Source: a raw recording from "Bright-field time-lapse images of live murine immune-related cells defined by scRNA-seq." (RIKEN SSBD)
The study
The depositors filmed single live mouse cells, then isolated each with an automated cell picker and assigned its type by single-cell RNA sequencing. One set covers three cell lines (T cell, leukemia, hematopoietic progenitor), the other primary blood CD4+ T, CD8+ T and B cells.

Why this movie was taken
It is one of many recordings in a collection linking the appearance of live cells to their sequenced type, and was not chosen for a particular event. It shows one leukemia-line cell; the file name suggests the three lines were imaged as a mixture. No treatment, stimulus or control is recorded; medium, temperature and substrate are unknown. Imaging is greyscale bright field, one focal plane, 20x objective, with no fluorescent marker: brightness is optical contrast and depends on focus. There are 30 frames, 1 min apart, from 0 to 29 min. The field is a 32 x 32 µm crop, enlarged 4x to 0.08 µm per pixel, with fixed contrast and no frames dropped or averaged. The crop appears to be re-centred on the cell in each frame (inferred), so travel across the dish cannot be measured and surrounding objects may shift with the crop. Any other cell in view is of unknown type.

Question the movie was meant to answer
What do the shape, outline and visible internal texture of a live cell of this type look like over half an hour, and do they change?

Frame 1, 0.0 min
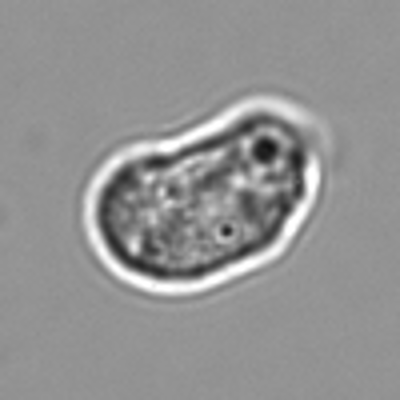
A leukemia-line cell is a proliferating white blood cell precursor, with a large nucleus, a thin rim of organelle-filled cytoplasm and an actin-myosin cortex under the membrane. Cortical tension normally rounds such a cell in suspension; local actin assembly or a weakened cortex lets it push out lamellae or blebs, and sustained front-rear asymmetry lets it crawl. With no stimulus recorded, the film tests how much this shape and internal texture change spontaneously over half an hour, in a cell whose identity comes from sequencing.

At the start the cell is already polarised rather than round: it is about 18 µm long and 11 µm wide, broad at one end and narrower at the other, with a shallow waist along one flank. The narrow end carries a faint, thin veil beyond the cell body, probably a lamella or shallow bleb, so this may be the leading end, though one frame cannot give direction. The outline is continuous and sharply refractile, which argues for an intact cell. The cytoplasm is granular, with a round inclusion about 2 µm across in the narrow end and a smaller one near the opposite flank, perhaps vacuoles or lipid droplets. No nuclear boundary is distinct, and an elongated dividing cell is not excluded, although no cleavage furrow encircles it.

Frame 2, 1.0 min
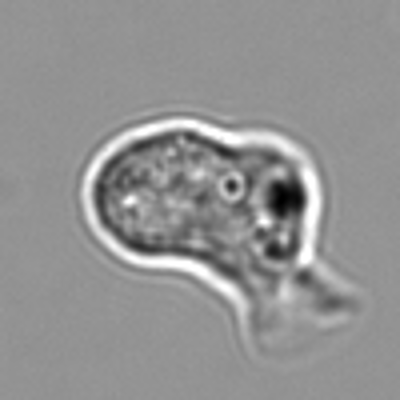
The cell has pushed out a broad, thin sheet from its formerly narrow end, so this pole is now the active one. The sheet reaches about 5 µm beyond the body within a minute. That is a lower bound on its rate and lies within reach of actin-driven growth, since free lamellae of leukaemic HL-60 cells extend at about 12 µm per minute (PMC5614560). Its low contrast, lack of granules and folded, uneven edge fit a ruffling lamella of branched actin that excludes organelles, whereas a pressure-driven bleb would more likely be a smooth dome. The earlier veil was probably a similar thin protrusion, but the new sheet emerges from a different side of that end, so the cell may have redirected its front or turned.

The opposite pole stays smooth and rounded, suggesting a cortex under tension. Large inclusions now crowd behind the sheet; the biggest looks larger and irregular, perhaps through clustering, overlap or focus rather than growth. The smaller ringed inclusion has probably shifted as the cytoplasm rearranged. Crawling remains unproven, since the crop follows the cell.

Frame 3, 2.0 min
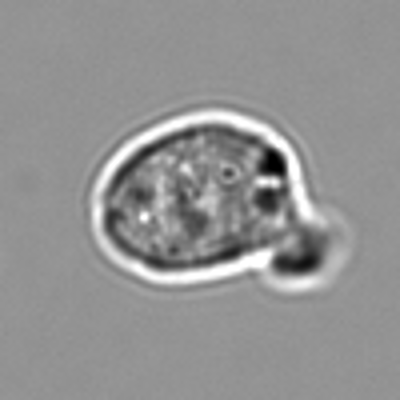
The cell has drawn its thin sheet in and shortened its body, so over this minute contraction seems to outweigh spreading. The broad, folded lamella has become a compact knob about 6 µm across that joins the body at a narrowed neck. Its stronger contrast suggests thicker cytoplasm, though focus may contribute, and a faint thin margin persists beyond it. Probably the lamellar actin disassembled or folded back while cortical myosin pulled the edge in. A bleb at the same weak site is an alternative, and a trailing uropod-like knob cannot be excluded without a measured direction of travel.

The body has lost its flank waist and is now about 17 by 13.5 µm, closer to the rounded shape favoured by cortical tension. Behind the protrusion, the irregular mass and its neighbour now appear as two dark inclusions with a bright gap between them, supporting overlap or clustering over growth. The larger one presses against the cortex, outside the knob, while the ringed inclusion stays nearby.

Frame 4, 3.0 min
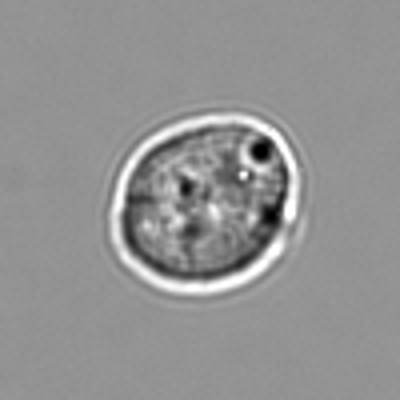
The cell has lost its knob and rounded up, so its polarity has collapsed for now. The body is about 15 by 14 µm with an almost uniformly curved outline, as expected if cortical tension again acts evenly around it. Only a slight break in the outline and a faint thin margin mark the old protrusion site. Myosin-driven contraction with actin reassembly under the membrane probably pulled the knob in. Losing it within about a minute suits bleb retraction as well as lamellar collapse. The knob could have tilted out of view or pinched off, but the residual margin favours retraction and no fragment is visible. This weakens the idea of a stable uropod or committed front.

The large inclusion is again a round body about 2 µm across, supporting earlier overlap rather than growth. A dark patch under the cortex near the protrusion site may be its former neighbour or drawn-in cytoplasm. The small bright spot beside the large inclusion may be the ringed one at another focus.

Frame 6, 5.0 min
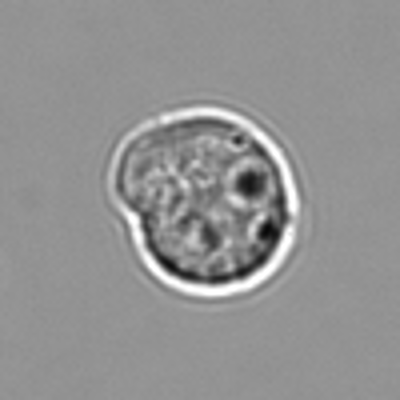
The cell finished rounding up and then broke symmetry again on nearly the opposite side from its old protrusion. At 4 min it was almost circular, about 14 µm across, with only a flattened stretch near the former knob. Within the next minute it pushed out a blunt dome about 8 µm wide, with a sharp notch on one flank. The smooth curve and weaker refractile edge suggest a thinner lobe filled by pressure-driven flow where the cortex softened or detached, as in a large bleb. Actin-driven spreading is possible too. The inclusions stay at the old protrusion side, so simple in-plane rotation of the earlier knob is unlikely. Switching sides argues against a fixed front, though crawling is still untested.

The dark patch at the old site now has a bright rim, favouring an inclusion over drawn-in cytoplasm. The large inclusion lies farther from the cortex and looks broader and softer, probably from defocus. The small bright spot may now be the dark ringed body near the cortex.

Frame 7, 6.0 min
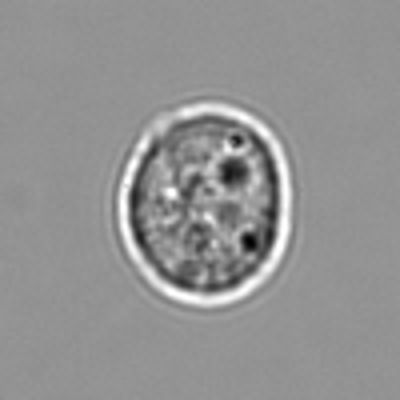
The cell has taken back its second protrusion, so its cortex is again holding a nearly smooth outline. The blunt dome and its flank notch disappeared within a minute, leaving an oval about 13 by 15 µm rather than a circle. Probably actin reassembled under the dome's membrane and myosin pulled it in. The speed allows a bleb, which in other cells retracts over one to two minutes (PMC4632591), but does not decide, because free lamellae of HL-60 cells also last only about a minute (PMC5614560). The bleb reading therefore rests on the dome's smooth shape; tilting of the dome out of view remains possible. A faint break in the outline persists near the dome's far shoulder, perhaps a thin remnant or weaker cortex. Two protrusions at different sites, each short-lived, suggest unstable polarity rather than a settled front.

The cytoplasm rearranged too: the large inclusion now lies beside the small ringed body, which barely moved, and the dark inclusion once against the cortex has separated from it. This unequal movement suggests internal flow or slight rolling rather than a simple crop shift.

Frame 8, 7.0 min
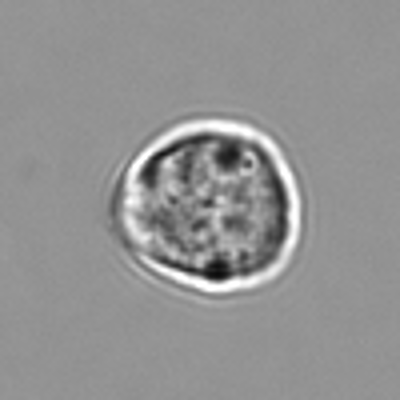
The cell has loosened its outline again on one flank, so the smooth state at 6 min was a pause rather than a return to stable roundness. Its long axis has turned: it is now a blunt, asymmetric form about 14 µm across, with straighter sides converging on a stretch some 5–6 µm wide. There the refractile rim is patchy and a thin, low-contrast margin lies just outside it, suggesting a shallow bleb or thin lamella beginning where the cortex is weaker. Focus or tilting could also weaken this edge. It lies several micrometres from the earlier break, so it is probably a new or spreading site.

The interior has moved unevenly. The large inclusion now presses toward the cortex with the ringed body beside it rather than outside it, and the dark inclusion, if the same one, now touches the cortex at a slight bulge. Rigid in-plane rotation does not fit; cytoplasmic flow as the cortex contracts, perhaps with rolling, fits better.

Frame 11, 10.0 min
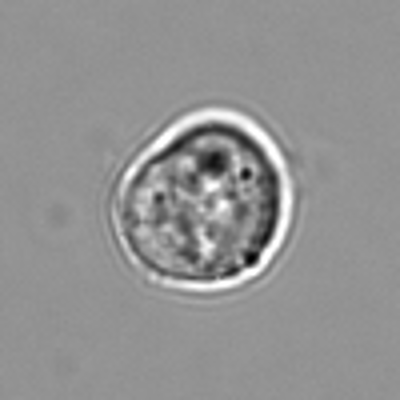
The cell completed a third cycle of protrusion and recoil, but this one carried the body along. The weak flank seen at 7 min was its starting point: by 8 min the strongly refractile rim had opened there behind a faint, pointed veil, and by 9 min a granule-poor lobe about 7 µm wide stretched the cell to roughly 18.5 µm. By 10 min the cell had shortened to about 14 by 15 µm. The lobe's uneven, wrinkled edge and the thin veil before it favour actin-driven ruffling, though a bleb reinforced by cortical actin could wrinkle too.

Myosin contraction probably drove the shortening, mostly from the rear. Judged against faint background specks that keep a constant spacing, the lobe drew back only 1–2 µm while the rear advanced about 6 µm between 7 and 10 min. This suggests a short crawling step of about 2 µm per minute, if the specks are a fixed reference. The rim is continuous again but thinner on the lobe side, with a shallow indentation on the adjoining flank.

The large inclusion stays a round body about 2.3 µm across and shifts between frames, which suggests cytoplasmic flow or rolling. The smaller dark bodies drop out at 9 min, so matching them is uncertain.

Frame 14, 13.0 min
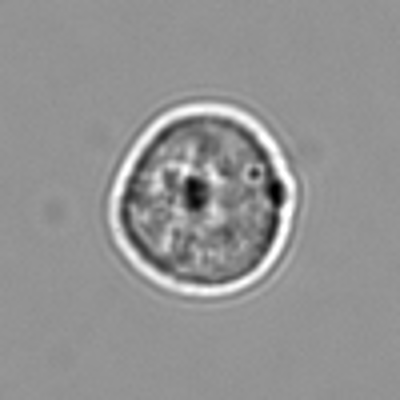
The cell ran a fourth cycle of protrusion and recoil, this time from the side where its rim had stayed thin after the third. By 11 min a thin, folded sheet reached about 4 µm out from a tapered body, with streaks and almost no granules, which favours actin-driven ruffling over a smooth bleb. By 12 min it was a shorter, broader veil, and by 13 min the cell had withdrawn it and become nearly round, with an evenly refractile rim. Cortical actin probably resealed there and myosin restored even tension. Unlike the third cycle, this one left the cell within about 1 µm of its starting place, judged against the background specks, so the sheet probably gained no useful grip. Reuse of this side suggests a weak polarity memory lasting several minutes, perhaps residual actin regulators or a softer cortex.

As the sheet retracted, the large inclusion moved from about 3 µm inside the rim to near the cell centre, consistent with backflow or rolling, while the ringed body moved less than 1 µm. The cortical dark body, if the same one, slid several micrometres along the edge and now bulges the outline, so it could be a submembrane vesicle or an attached particle.

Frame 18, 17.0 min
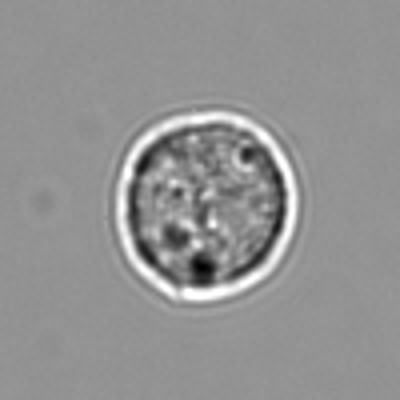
The cell has entered its longest quiet spell so far: for four minutes its cortex holds the outline without a clear lamella or bleb. It stays about 14–15 µm across with a strongly refractile rim, except at 16 min, when one end tapers and the cell lengthens to about 16.5 µm. That end recoils within a minute, leaving a small rim break. With no thin veil beyond it, the taper suggests a brief cortical imbalance rather than actin-driven spreading. Myosin tension probably dominates for now, though tilting could also alter the profile.

The interior remains active. The large inclusion shuttles 2–4 µm between successive frames up to 16 min while the ringed body stays near the same cortex, favouring local cytoplasmic flow over rigid rotation. The dark cortical body vanishes at 15 min; a similar one lies against a distant stretch of cortex at 17 min, beside the rim break. It may have travelled out of focus, but identity is uncertain. The softer dark patch nearby is probably the large inclusion, defocused, and if so it moved less than 1 µm in the last minute.

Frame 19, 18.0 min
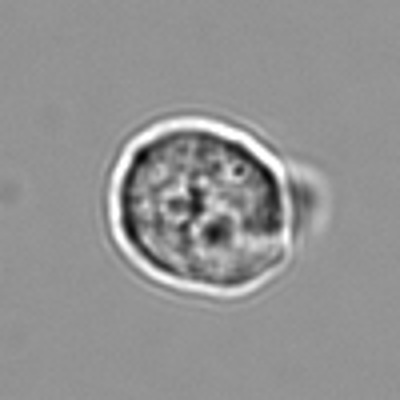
The cell has ended its quiet spell by pushing out a thin lobe about 7 µm wide and 3.5 µm long, while its body stays compact at about 14–15 µm. The lobe is a faint, curved cap without visible granules, and the body's rim still runs beneath it, flattened and thinner. That arrangement fits membrane lifting off a persisting cortex, as in a bleb. A curved lamella slightly out of focus could look similar, and its soft, incomplete edge leaves the choice open. The lobe did not arise at the rim break seen at 17 min but roughly a third of the way around the cell, so that break did not predict the next protrusion.

The adjoining cortex is also thinner and pulled into a blunt corner, with a pale, granule-poor wedge inside, perhaps where cytoplasm is flowing or the cell is thinning. The large inclusion shifted about 3 µm toward the active side, while the ringed body moved only about 1.5 µm in a different direction, again favouring uneven flow or rolling. The dark cortical body is no longer visible at its former site.

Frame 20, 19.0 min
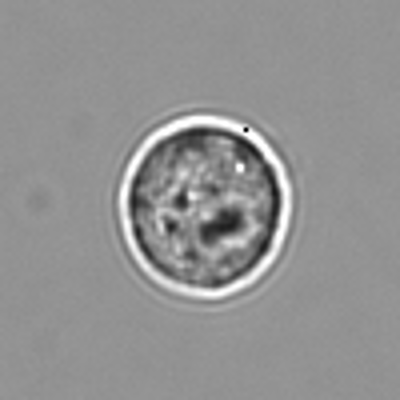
The cell has taken back its fifth protrusion and is nearly round again, about 14 by 15 µm. The faint cap is gone within a minute, and the blunt corner beside it has smoothed into a continuous, evenly refractile rim. Probably cortical actin rebuilt under the lifted membrane and myosin evened the tension. This speed fits the bleb reading but does not exclude a lamella, and the cap could have tilted out of view.

The pale wedge inside the corner has vanished too, so it was probably a temporarily thinned or granule-poor region that cytoplasm has refilled. The ringed body stays in place but has switched from a dark centre to a bright spot, most likely because it changed height relative to focus as the cell rounded or rolled. The large inclusion now looks elongated and two-lobed, about 3.5 µm long; overlap with a neighbour is likelier than growth. The tiny dark dot on the rim is probably a saturation artefact rather than the cortical body returning.

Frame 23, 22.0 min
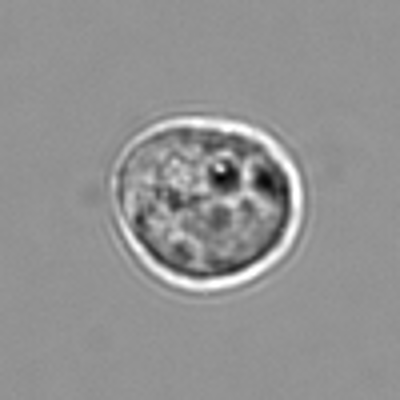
The cell stays compact for two minutes, then slackens on the side away from its large inclusions. At 20 min it is about 14–15 µm across with a strong rim. At 21 min a tiny patch projects from that side through a gap in the rim, so it is more likely a small membrane protrusion than debris, though a particle touching the edge is not excluded. By 22 min the side bulges gently, the cell is about 15.5 by 13.5 µm, and the rim there has fallen to about half its contrast elsewhere. Cortical myosin tension has probably dropped locally, starting near the patch and letting cytoplasm push outward, though tilt could thin the rim too. No sheet or large bleb has separated from the body.

The two-lobed mass resolves into two touching dark bodies at 20 min, confirming overlap rather than growth. By 22 min two similar bodies lie about 3.3 µm apart, one near the cortex, probably the same pair separated by cytoplasmic flow or rolling. The bright spot on the other may be the ringed body overlapping it. A curved dark line at 20–21 min, perhaps a nuclear fold, is gone.

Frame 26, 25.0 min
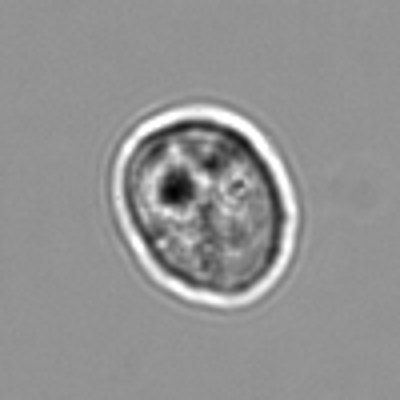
The cell completed a sixth cycle of protrusion and recoil, starting from the flank that had slackened at 22 min, and again moved its body toward the protruding side. By 23 min a granule-poor lobe about 8 µm wide, notched at its base, stretched the cell to roughly 18 µm. Its smooth front with a weak rim suggests pressure-driven bulging through a weakened cortex, while the faint veil beyond may be actin-rich lamella. By 24 min only a thin, crumpled remnant was left at a gap in the rim; lamellae of HL-60 cells often collapse into such tangles (PMC5614560), which supports some lamellar actin here. By 25 min the cell was a closed oval of about 16.5 by 13 µm. Against the fixed-spacing background specks, the trailing side advanced about 3 µm after 22 min, so the cell shortened partly by bringing up its rear, probably through myosin contraction. The reoriented long axis could reflect uneven tension or rolling.

The bright spot moved to the large inclusion's edge at 23 min, supporting a separate, overlapping body. During recoil the large inclusion moved toward the retracting side, so simple backflow cannot explain its motion; forward cytoplasmic flow, rolling or internal rearrangement fits better. The small ringed body at 24–25 min may be the earlier one.

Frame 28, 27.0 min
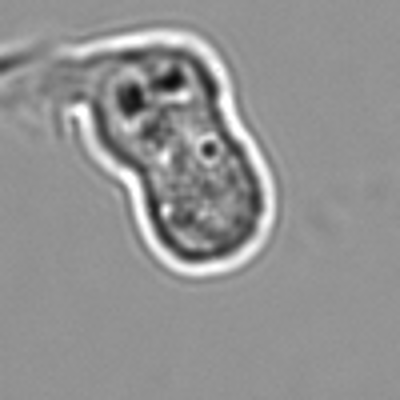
The cell has broken symmetry for a seventh time, as strongly as at the film's start. At 26 min it is still a closed body, now about 17 µm long, but its rim has a gap at the end holding the large inclusions. Against the background specks the body has already shifted about 4 µm toward that end since 25 min, so movement may have begun before the large protrusion. By 27 min a streaked, granule-poor extension about 6–7 µm wide leaves the body close to that end, running at least 6 µm to the field edge, so its full length is unknown. The streaks fit a folded lamella of branched actin better than a smooth bleb, though contact with a neighbour just outside the field is possible.

The body has narrowed to a waist about 9–10 µm wide, probably through cortical myosin contraction that could also push cytoplasm toward the weak end. The waist appeared within a minute alongside the protrusion and is shallow, making a division furrow unlikely. Two dark inclusions now sit just behind the extension, while the ringed body lies near the waist. This polarised shape, with protrusion on the side toward which the body moved, fits crawling.

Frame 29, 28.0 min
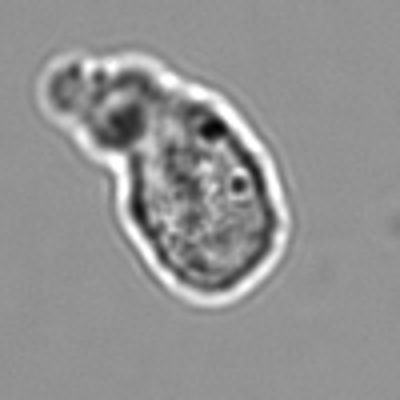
The cell has turned its thin, streaked extension into a thick, two-lobed protrusion, making it about 23 µm long, among its most elongated shapes so far. The protrusion is roughly 8–9 µm long, with a rounded outer lobe and a refractile edge, so the sheet probably folded back or filled with cytoplasm under cortical pressure; blebbing from the earlier lamella could also contribute. Its free, closed tip makes the neighbour contact I raised at 27 min unlikely.

A soft dark body about 3 µm across now sits in the inner lobe, probably the large inclusion, defocused, though a thick membrane fold could look similar. The second dark inclusion stays in the main body against the cortex, so the pair has probably separated from about 3.5 to 7 µm as cytoplasm flowed forward. The ringed body now lies in a broader body, and the narrowing has shifted to the protrusion's base. That mobility further argues against a division furrow and fits changing cortical contraction, though crawling remains untested.

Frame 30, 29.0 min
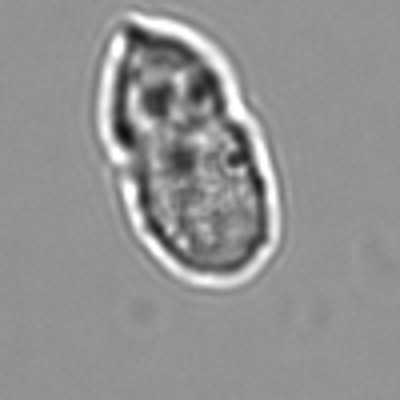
The cell has kept its seventh protrusion rather than recoiling, and has broadened it into a cytoplasm-filled front. The two-lobed extension is now one tapered compartment about 10 µm wide with a sharp tip and a strong rim, and the cell remains about 22 µm long. The rear body has narrowed slightly, so cortical contraction there probably pushed cytoplasm forward while the folded lobes merged or unfolded; a change in tilt could add to this. The rear is also coming along: against the background specks its end has advanced roughly 4–5 µm since 26 min, so the cell appears to be crawling toward this front, provided the specks are fixed.

The second dark inclusion appears to have followed the large one into the front, bringing the pair back to about 3.5 µm apart, so their wide separation at 28 min was brief. The ringed body lags, now against the cortex behind the waist. That waist is staggered, with a notch on one flank and a rim gap on the other, unlike a symmetric division furrow.

The movie ends here, so whether this front persists is unknown. Over half an hour, the cell repeatedly changed shape and rearranged its interior without a recorded stimulus.

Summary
A leukemia-line cell is shaped by two opposing activities: actin-myosin tension in its cortex rounds it up, while local actin assembly or a weakened cortex lets it push outward. No molecules were labelled, so these mechanisms are inferred from shape and speed, and speed separates them poorly: in other cells blebs retract over one to two minutes (PMC4632591) and free lamellae last about one (PMC5614560). The cell began polarised, spread a thin sheet at 1 min, and was nearly round by 3–4 min. Further protrusions appeared at 5, 8–9, 11–12, 18 and 23 min, each largely or wholly lost within one or two minutes. Some were smooth and bleb-like, others folded like lamellae. Between them the cell returned to a compact body roughly 13–17 µm across, with its longest quiet spell at 13–17 min. Not every cycle was futile: against background specks the rear advanced about 6 µm during the third cycle and about 3 µm during the sixth, but the fourth and fifth left almost no net movement. The seventh protrusion, from 27 min, thickened and filled with cytoplasm, and apparently with large inclusions, leaving the cell about 22 µm long at 29 min as its rear followed. Inclusions moved unevenly throughout, suggesting internal flow, rolling or both.

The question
The movie answers this partly. Shape and outline clearly change: the cell is elongated at 0 min, notched by a dome at 5 min, nearly round at 13 min, a smooth oval at 22 min and waisted and tapered at 29 min. The refractile rim thins or opens at many protrusion sites and usually closes on recoil. The cytoplasm stays granular with a few dark inclusions, but their arrangement changes; their apparent size and sharpness also depend on focus. No clear nuclear boundary or completed division appears. One cell cannot show what is typical of this leukemia line: of three other recorded cells of the line, two keep a lasting narrow process and one stays round with small, changing protrusions. Re-centring hides travel unless the background specks are accepted as fixed, and one-minute sampling can miss faster events.

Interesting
1. The cortex may weaken before it protrudes. A thin or patchy rim preceded protrusions at 8, 11, 23 and, close to the site, 27 min, but the rim was strong at the future sites of the 5 and 18 min protrusions. Weakening is therefore not a necessary sign at this sampling. Confidence is low to moderate, since tilt also thins the rim. Faster imaging with F-actin, myosin and membrane reporters could test this.

2. Protrusions may move the cell only when the body follows into them. The third, sixth and seventh cycles carried the cell forward, while the fourth and fifth did not. The last protrusion may have stabilised because cytoplasm and inclusions entered it, or it may simply have been filmed before recoil. Filling is fairly clear at 28–29 min; stabilisation is very uncertain, and the displacements assume the specks and stage were stable. Longer, uncropped movies of many cells could compare the lifetimes of filled and empty protrusions and measure crawling directly.

3. The large inclusions, about 2 µm across, could be lipid droplets, vacuoles or endolysosomes, and they move differently from the small ringed body. Their presence is certain, their identity unknown, and matching between frames imperfect. Lipid and lysosome dyes with three-dimensional tracking could identify them and separate flow from rolling.

